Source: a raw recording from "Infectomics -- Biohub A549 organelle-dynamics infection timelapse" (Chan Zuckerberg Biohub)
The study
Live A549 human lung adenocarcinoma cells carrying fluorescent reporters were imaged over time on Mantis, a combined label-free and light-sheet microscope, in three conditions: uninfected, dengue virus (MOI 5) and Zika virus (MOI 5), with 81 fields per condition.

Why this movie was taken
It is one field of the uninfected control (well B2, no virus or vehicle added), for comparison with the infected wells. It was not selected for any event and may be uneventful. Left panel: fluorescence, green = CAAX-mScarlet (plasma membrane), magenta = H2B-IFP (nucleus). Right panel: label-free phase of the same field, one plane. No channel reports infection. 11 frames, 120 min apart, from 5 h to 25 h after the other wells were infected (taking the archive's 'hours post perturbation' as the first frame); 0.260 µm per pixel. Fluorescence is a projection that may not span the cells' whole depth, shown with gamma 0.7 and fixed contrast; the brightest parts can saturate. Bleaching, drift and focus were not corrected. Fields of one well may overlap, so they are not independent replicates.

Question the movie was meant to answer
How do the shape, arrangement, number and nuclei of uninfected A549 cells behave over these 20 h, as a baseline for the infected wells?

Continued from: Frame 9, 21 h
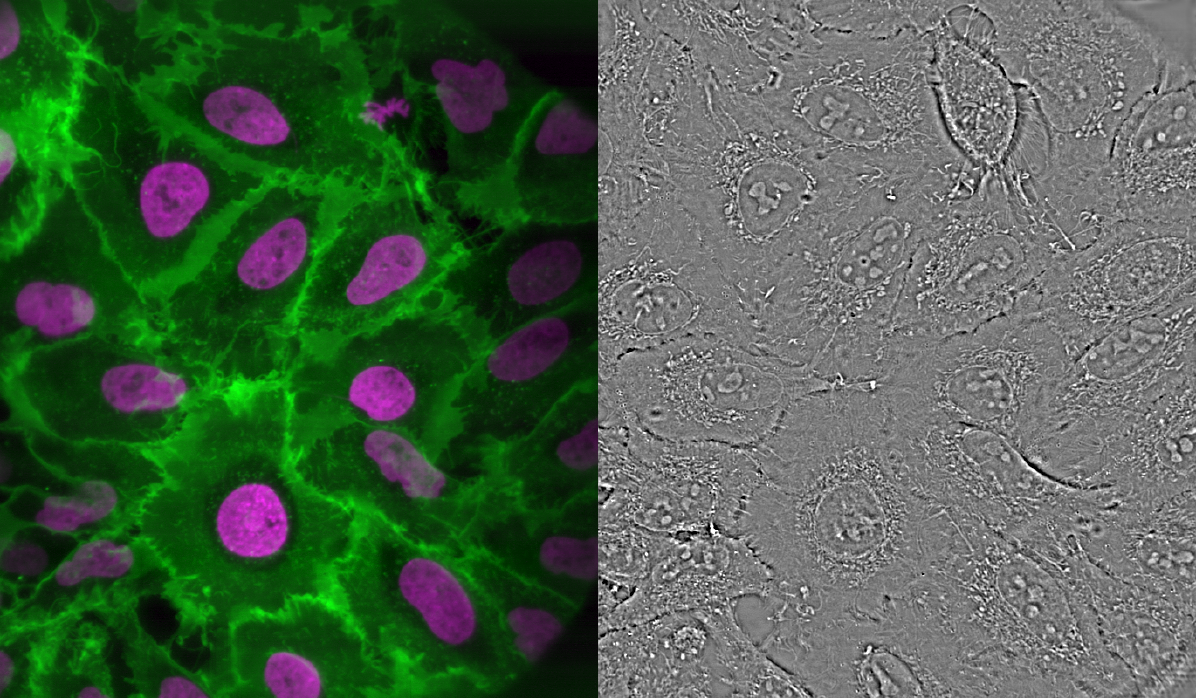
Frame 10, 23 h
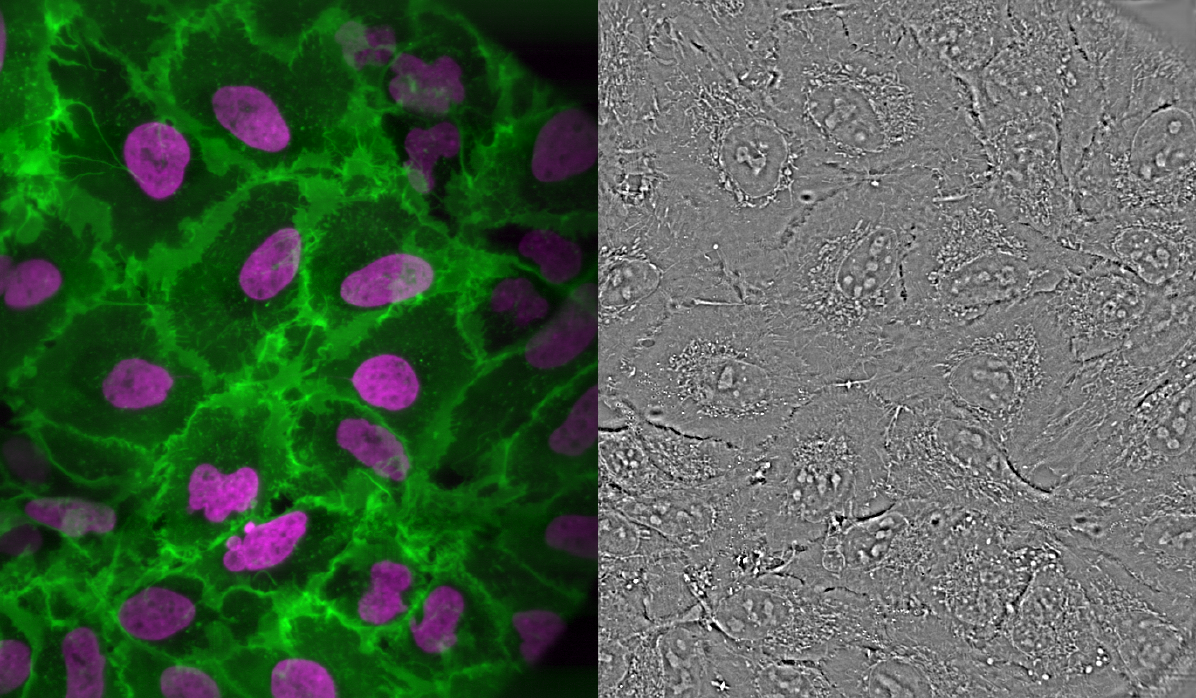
Four uninfected cells have probably divided within two hours, the busiest interval so far. The lower-central cell's large round nucleus has been replaced by two smaller, decondensed nuclei in adjoining cells, one deeply notched. Small round H2B bodies bud from or sit beside the other, probably micronuclei or nuclear blebs, as expected if chromosomes lagged and gathered their own envelope. So such segregation errors can arise without virus.

In the lower right, a single large oval nucleus has given way to two small, lobed ones, fitting early G1 before full re-expansion. Near the right edge another oval nucleus has been replaced in the same way by two small nuclei, each about half its area. The upper-right mitotic cell is gone; its daughters are probably the two small, irregular nuclei now flanking the larger lobed nucleus, which was already there beside the mitotic cell at 21 h.

The bridged central nuclei bear H2B points facing each other, and a faint, patchy thread continues between them over about 46 µm, past a dense phase knot. This favours a stretched, still largely intact chromatin bridge.

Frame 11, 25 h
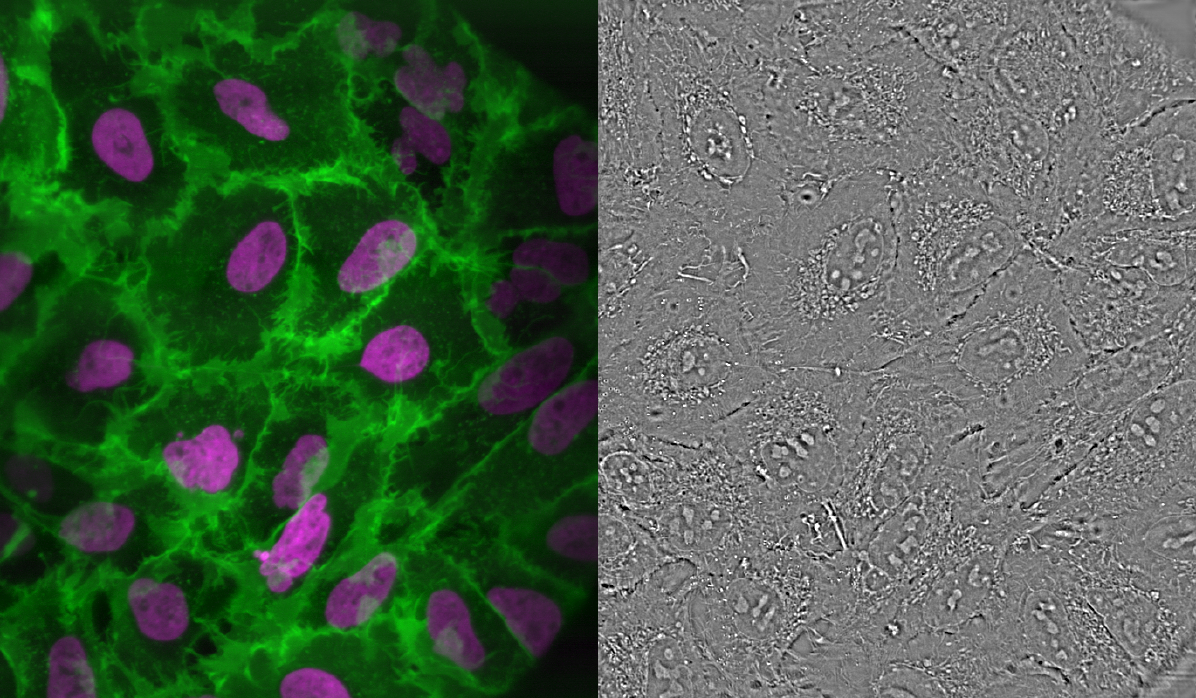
The uninfected cells move from division into early G1, and I see no mitotic figure. The two lower-central daughters have pulled apart, about doubling the distance between their nuclei, and a neighbour's nucleus now lies close beside the lower one. The upper daughter's nucleus has enlarged and its deep notch has largely filled, as expected when import and decondensation continue. Small H2B bodies now lie beside it, and others still cluster at its sister's end, so probable micronuclei or blebs accompany both daughters. The lower-right pair has likewise separated, with larger, smoother nuclei.

The right bridged central nucleus has become teardrop-shaped, its point facing its partner along a very faint H2B thread now about 58 µm long; phase shows a fine line with a dense knot between the cells. This suggests tension on a still-attached bridge, perhaps alongside a persistent midbody, at least 14 h after the first thread was visible. In other human cells bridges had a median lifetime of about 10 h and broke under actomyosin force when stretched (PMC7347108), so this one is long-lived but not exceptional.

Across this baseline, cells divide repeatedly, respread and crowd the sheet without clear death. Lobed nuclei and probable segregation errors therefore cannot by themselves be attributed to virus.

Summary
These uninfected A549 cells built a nearly closed sheet by migrating, spreading and dividing. At 5 h they formed a loose patch, with thick CAAX-rich ruffles facing bare substrate. Protrusion probably runs on actin assembly, with weak contacts letting cells repolarise and exchange neighbours, as at 7 h. Cells then spread into the gaps, taking bare substrate from nearly 30% of the field at 5 h to about 3% at 15 h and under 1% by 17 h, and large free-edge ruffles became scarce.

Proliferation added to the crowding. A touching rounded pair at 5 h was probably finishing mitosis. Two divisions were inferred at 9 h and probably another by 13 h. A cell with condensed chromosomes at 13 h had become two flattened cells by 15 h. Mitotic rounding reopened small gaps locally, notably around the upper-right cell at 21 h, and respreading refilled them. One or two further divisions had followed by 21 h and probably four by 23 h. Daughter nuclei enlarged and smoothed over the next hours, as expected in G1. Chromosome segregation was imperfect in some cells: both pairs of 9 h sisters were joined by chromatin bridges from 11 h.

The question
Partly. Cells went from a loose, ruffling patch (5 h) through spreading (11–15 h) to near confluence (from 17 h). Visible nuclei, including faint and edge-cut ones, rose from about 16 to 29. Roughly ten divisions contributed, most inferred, but cells also crossed the field edges, so this is not a growth rate. Nuclei were mostly oval and decondensed, yet indented or lobed ones occurred throughout (5, 11, 15, 25 h). No death was clear.

The 2-h interval hides most mitoses and makes lineages uncertain, while limited depth coverage can distort nuclear outlines and hide the chromatin of rounded cells. One field cannot give the well's variability, or show any difference from infected cells.

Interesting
1. H2B threads joined both 9 h sister pairs by 11 h. The free-edge pair's was stretched to about 24 µm at 13 h and interrupted at 15 h; the central pair's lengthened from a few µm to about 58 µm at 25 h, dimming as it went, with a dense phase knot between the cells that may be a midbody. These are probably chromatin bridges drawn out by migration, consistent with other work in which bridges last hours into interphase and break under actomyosin force (PMC7347108). Confidence is high that the threads are real, moderate that the first broke. Test with full-depth imaging every few minutes from anaphase, DNA, lamin and midbody staining, and myosin inhibition.

2. Small H2B bodies beside both lower-central daughters (23–25 h) may be micronuclei or blebs from lagging chromosomes. Confidence is moderate that they are nuclear-derived, low on the cause. Follow mitosis in 3D and stain centromeres, lamin and γH2AX; score frequency across all conditions.

3. Nuclear lobing may be reversible: the left cell's bilobed nucleus shallowed by 15 h, nearly smoothed by 17 h and was indented again at 19 h. Its H2B area also fell by about a third from 15 to 19 h and mostly recovered by 21 h, so partial depth coverage could explain some of this. Confidence is low to moderate that shape changed, low on the mechanism. Test with a full-depth lamin reporter and acute actomyosin or microtubule inhibition.

